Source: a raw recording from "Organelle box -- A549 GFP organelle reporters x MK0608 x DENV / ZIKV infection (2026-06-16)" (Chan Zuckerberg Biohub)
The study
Live human lung adenocarcinoma A549 cells carrying a GFP organelle marker and an mCherry virus reporter are filmed in 3D on a spinning-disk confocal, with or without dengue or Zika virus, and with MK-0608 (an inhibitor of viral genome replication) or DMSO.

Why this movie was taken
It is one of 8 fields of well B1, uninfected with 30 µM MK-0608; the collection compares this with uninfected DMSO and with dengue-infected wells with either treatment. Top left: GFP-SEC61B, marking endoplasmic reticulum (maximum projection, perhaps not the cells' whole depth). Top right: label-free phase, one plane. Bottom left: mCherry pAL40, a dengue infection sensor; from general knowledge, not the record, such sensors are anchored in the endoplasmic reticulum and enter the nucleus once cut by viral protease. Bottom right: merge, GFP green, mCherry magenta. Four frames, at 0, 6, 12 and 18 h after the first; 0.353 µm per pixel. Cells can move, divide or detach unseen between frames. Fluorescence has gamma 0.7 and fixed contrast, and bright parts can saturate; bleaching, drift and focus are uncorrected. Fields of one well may overlap.

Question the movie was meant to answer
Without virus but with the drug, do the endoplasmic reticulum marker, the sensor's location and the cells' shape and number change over 18 h, and how?

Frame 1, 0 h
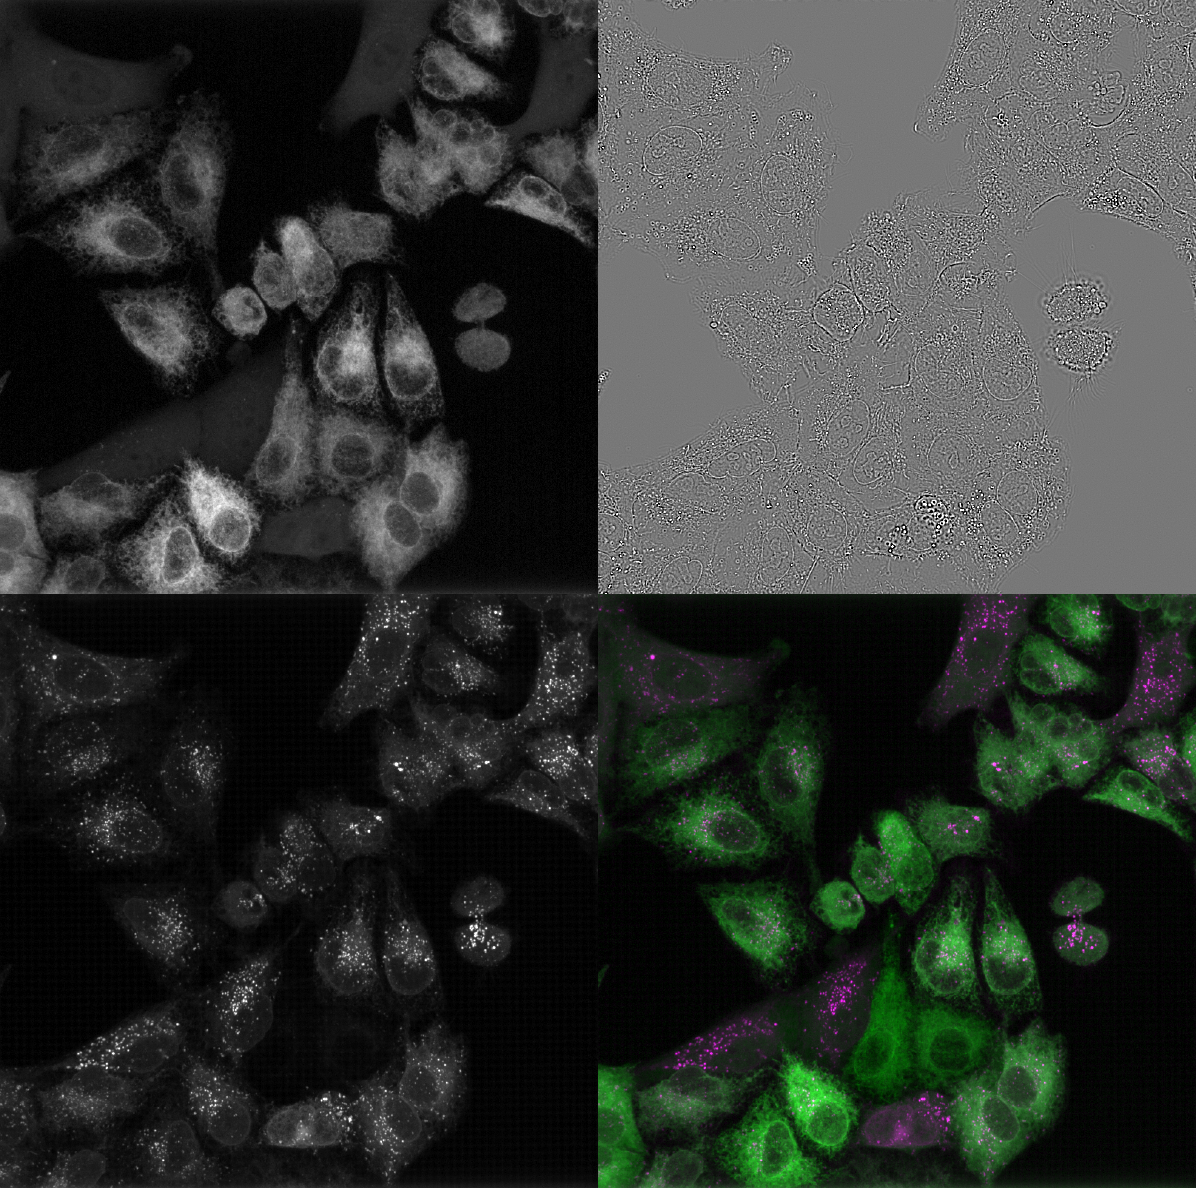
These A549 lung carcinoma cells carry GFP on SEC61B, a subunit of the channel that passes new proteins into the endoplasmic reticulum (ER). Because the ER is continuous with the nuclear envelope, SEC61B outlines both. Dengue normally replicates on ER membranes, where its protease would cut the sensor and send mCherry into the nucleus. MK-0608, a nucleoside analogue, blocks viral RNA synthesis; with no virus here, the field tests whether drug, culture and imaging alone disturb ER, sensor or growth.

At the start the ER looks healthy: spread cells have dense perinuclear membrane, a lacy periphery, and sharp envelope rims around darker nuclei. The sensor lies faintly over the cytoplasm and nuclear rim, with most nuclei dark, as expected if it is uncut. It also gathers in bright, often juxtanuclear puncta, probably lysosomes or aggregates. Even the compact cell with the strongest diffuse sensor fits this: the signal rims two nuclei and is densest between them, at about three times the level over either nucleus, so this cell looks binucleate and uncut.

Expression varies: some cells have strong sensor but little SEC61B, and two neighbours show the reverse, so brightness alone says little about drug response. Two rounded daughters still joined by a thin bridge are finishing cytokinesis, so at least some cells are cycling in this subconfluent culture.

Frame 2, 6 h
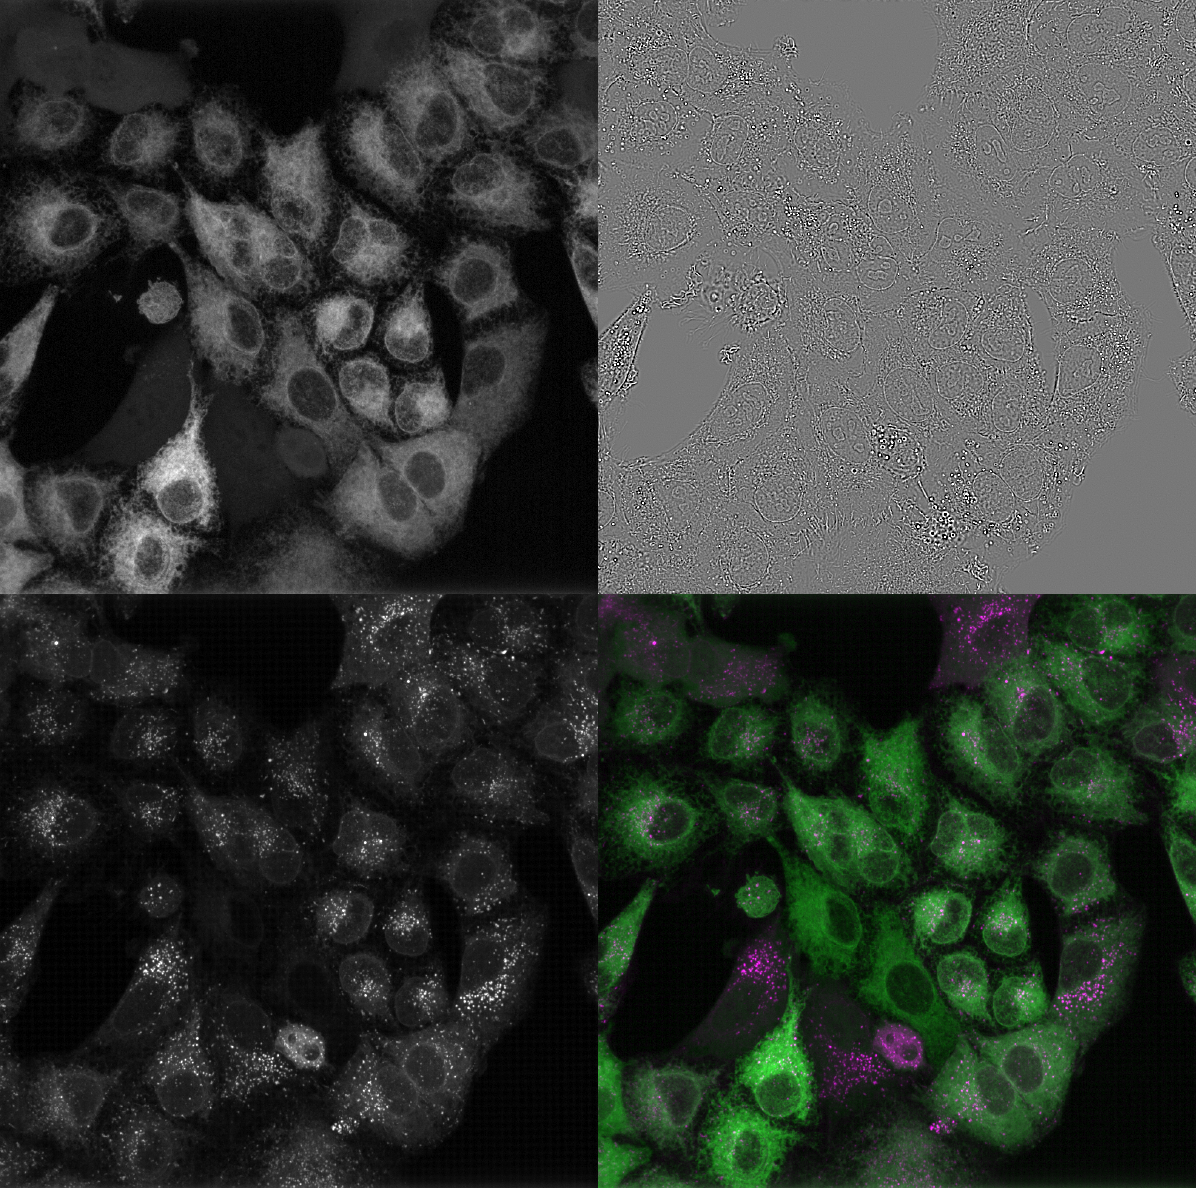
Over these 6 h the cells keep proliferating and migrating, with no sign of sensor activation. Where two elongated SEC61B-bright sisters lay side by side, four smaller, rounder cells of similar brightness now sit, so both probably divided unseen. Each has a closed envelope rim and dense perinuclear ER, meaning its nucleus has reassembled. The pair caught in cytokinesis has probably respread at the colony's edge, one of them keeping the brightest sensor puncta. The two sensor-poor neighbours, traceable by their expression, have moved roughly 25 and 50 µm toward the gap. Cell-free area falls from about 19% to 9% of the field, and immigration may add to the higher cell number.

The peripheral ER stays lacy and most nuclei stay dark for sensor. The compact sensor-bright cell has contracted further, but its sensor still surrounds two dark areas, probably its two nuclei, so it shows no cleavage; whether it is rounding up temporarily or under stress cannot be told. One rounded cell beside debris could be mitotic or dying. Lobed or multiple nuclei were already present at 0 h, so they cannot be dated to this interval or pinned on the drug.

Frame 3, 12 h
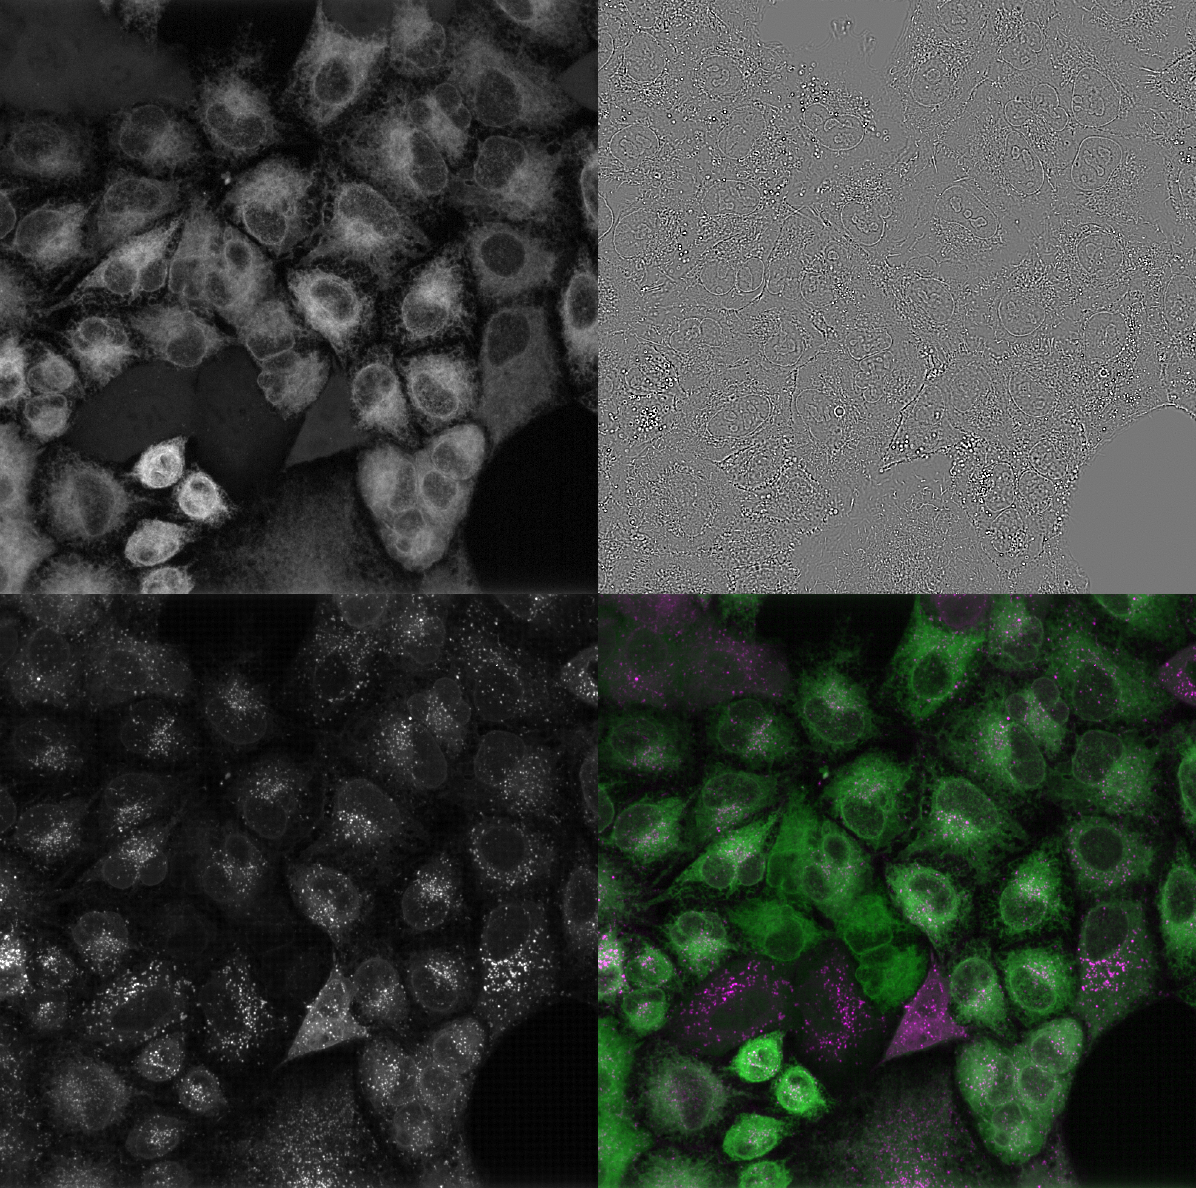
The colony keeps growing through further divisions and closes its central gap, while ER and sensor stay essentially normal. The two brightest SEC61B cells low in the field are replaced by four compact cells of matching brightness, so both probably divided unseen. The two sensor-poor cells have become four, still nearly without sensor, so both of these probably divided too; two abut like sisters. The fourth lies against or under a sensor-bearing cell that itself seems to have two unequal nuclei, so what looks like one large multinucleate cell mid-colony is at least two overlapping cells. The four small cells seen at 6 h have probably respread, regaining broad cytoplasm and lacy peripheral ER, as expected in interphase. At the edge, a cell pair with two nuclei is now a tight cluster with four and one smaller body, from division or multinucleation.

A spread, triangular cell with strong diffuse sensor now sits near where the compact sensor-bright cell was. It is probably that cell, respread: its sensor again surrounds two darker nuclei at about half the cytoplasmic level. With nuclei elsewhere dark beside perinuclear puncta, nothing indicates cleavage. The rounded cell beside debris cannot be followed. MK-0608 evidently does not block proliferation here, though slowing cannot be excluded without DMSO.

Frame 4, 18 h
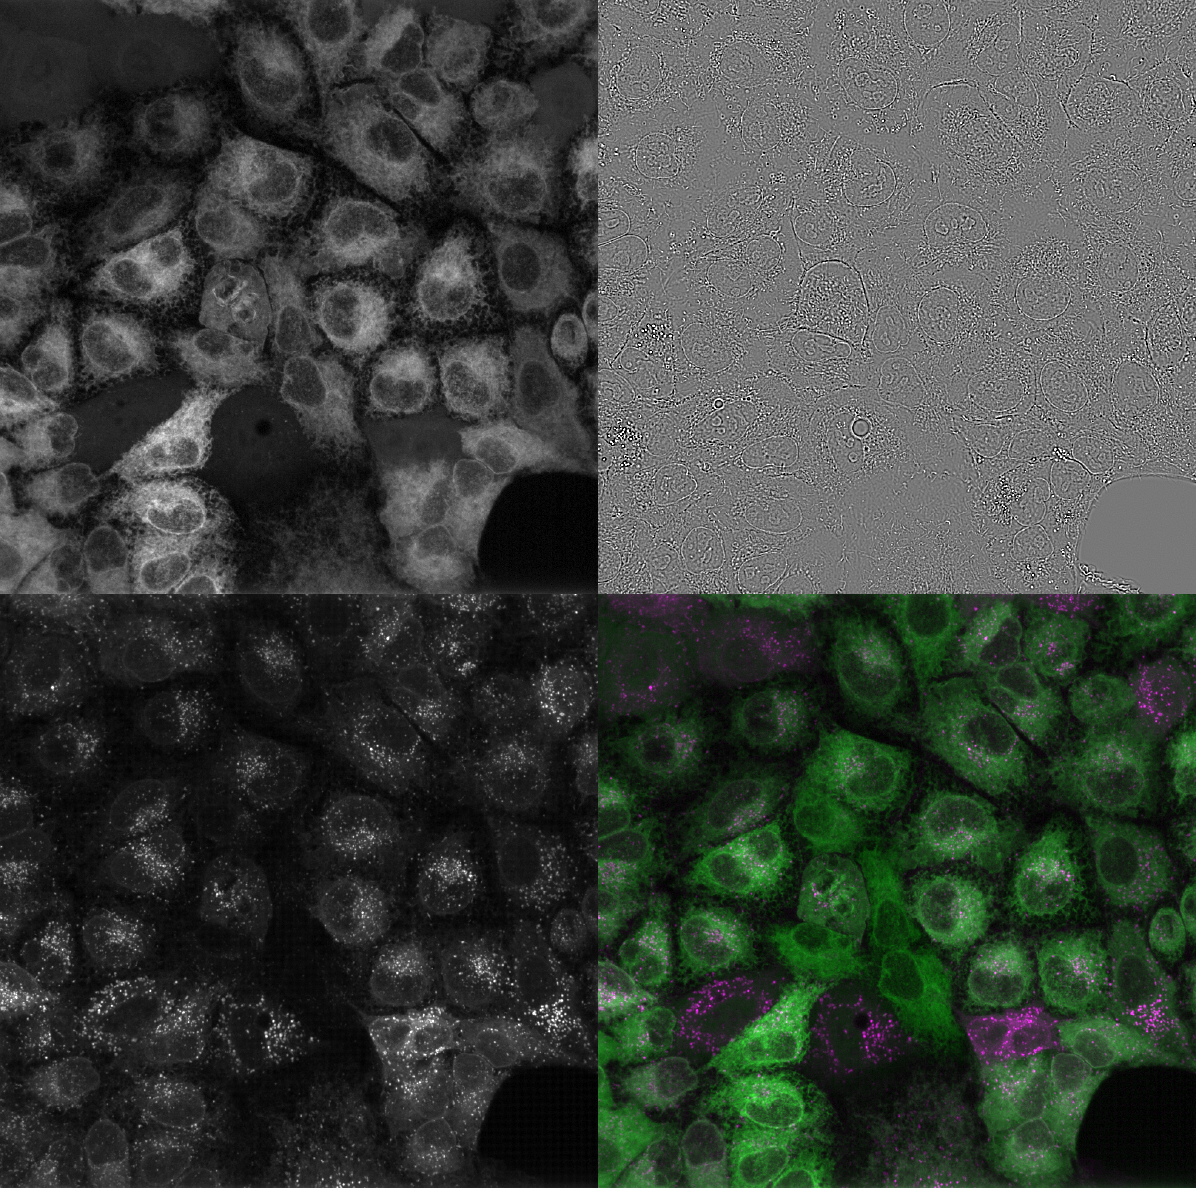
The cells finish respreading and fill most remaining space, with no sign of sensor activation; about 2% of the field is still cell-free. The compact bright sisters are now broad, with lacy interphase ER. Mid-colony, the sensor-bearing cell that overlapped a sensor-poor neighbour has probably become a smooth-edged cell without the nuclear outline its neighbours show in phase. Bright, irregular SEC61B membrane surrounds two dark centres in it. This suggests mitosis, with ER gathered around chromosomes or spindle, but the stage is unclear: the earlier cell seemed to have two nuclei, so the centres need not be separating chromosome sets, and abnormal mitosis or stress remains possible. The four sensor-poor cells have spread apart and keep their low sensor.

The tight edge cluster has flattened into apparently separate cells, still with four main nuclei, which favours division over multinucleation for at least part of it. The sensor-bright triangular cell has probably shifted some 30 µm to lie beside them; two nuclei, clear in phase, are dark for sensor, so it is uncut. Elsewhere, perinuclear puncta and mostly dark nuclei persist.

In one SEC61B-poor cell, a refractile inclusion excluding both markers has widened from about 3 to 6 µm, probably a growing vacuole or lipid droplet. Over 18 h, drug without virus leaves ER and sensor broadly stable while cell number rises; subtle drug effects need the DMSO comparison.

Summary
SEC61B belongs to the channel through which new proteins enter the ER, and it marks a membrane network continuous with the nuclear envelope. Uncut, the dengue sensor should stay on that network; viral protease would release mCherry into the nucleus, as in a published ER-anchored dengue reporter of this kind [PMC9640912]. MK-0608 targets viral RNA synthesis [PMC4862633], so these uninfected A549 cells should simply grow.

They do. At 0 h spread cells have dense perinuclear ER, lacy peripheral ER and mostly sensor-dark nuclei, and two rounded daughters are finishing cytokinesis. By 6 h four small cells with closed nuclear envelopes replace two bright sisters, implying unseen divisions. By 12 h another bright pair has probably become four, two sensor-poor cells have also become four, and cells have largely closed the central gap. By 18 h the compact sisters have respread with interphase ER, and one smooth-edged cell is probably in mitosis, at an unclear stage. Sensor puncta stay mainly perinuclear throughout, probably in lysosomes or aggregates. Cell-free area falls from about 19% of the field to 9, 5 and 2%.

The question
Largely answered for this field. Across all four frames ER organisation is broadly stable, changing mainly as cells divide and respread, and the sensor stays cytoplasmic and punctate with no visible nuclear entry. Even the most sensor-bright cell, probably the same one throughout, has two nuclei darker for sensor than its cytoplasm in every frame. Cells visible in the field rise from about 36 to 42, 51 and 56 (approximate counts), through probable divisions plus possible immigration. There is no obvious mass death, though detachment could be missed. In two uninfected DMSO fields of the same experiment the ER and sensor look alike and the gaps also close, so no gross drug effect stands out; slower growth or subtle effects would need many fields. In a dengue-infected DMSO field the sensor fills most nuclei and SEC61B condenses into bright juxtanuclear masses by 12 h, so the sensor can respond and its silence here is meaningful. Antiviral action is not tested by this movie.

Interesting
1. Sensor-poor, SEC61B-positive cells go from two at 0 and 6 h to four at 12 and 18 h, still sensor-poor. Sensor loss or silencing may be inherited, leaving a lineage blind to infection; similar cells occur in DMSO fields. Moderately sure. Test: sort these cells, measure transgene copies and expression over generations, then infect them.

2. Several cells have lobed or multiple nuclei, and the 18 h mitotic-looking cell, with irregular membrane figures and no furrow, probably had two nuclei beforehand. Some divisions may fail, although overlapping cells mimic this in projection, as one mid-colony group at 12 h did. Multilobed nuclei also occur in DMSO fields, so they need no drug. Low to moderate confidence. Test: DNA and membrane dyes, imaging every few minutes, with DMSO and untreated parental controls.

3. Some large, flat cells combine very weak SEC61B with abundant sensor puncta, and one has a marker-free inclusion that doubles in width between 12 and 18 h. This could reflect sensor overload, lysosomal turnover or senescence; mCherry is known to keep fluorescing in lysosomes [PMC3931630]. The inclusion is probably a vacuole or lipid droplet. Low confidence. Test: lysosome and lipid dyes, senescence staining, and sensor-dose comparison.

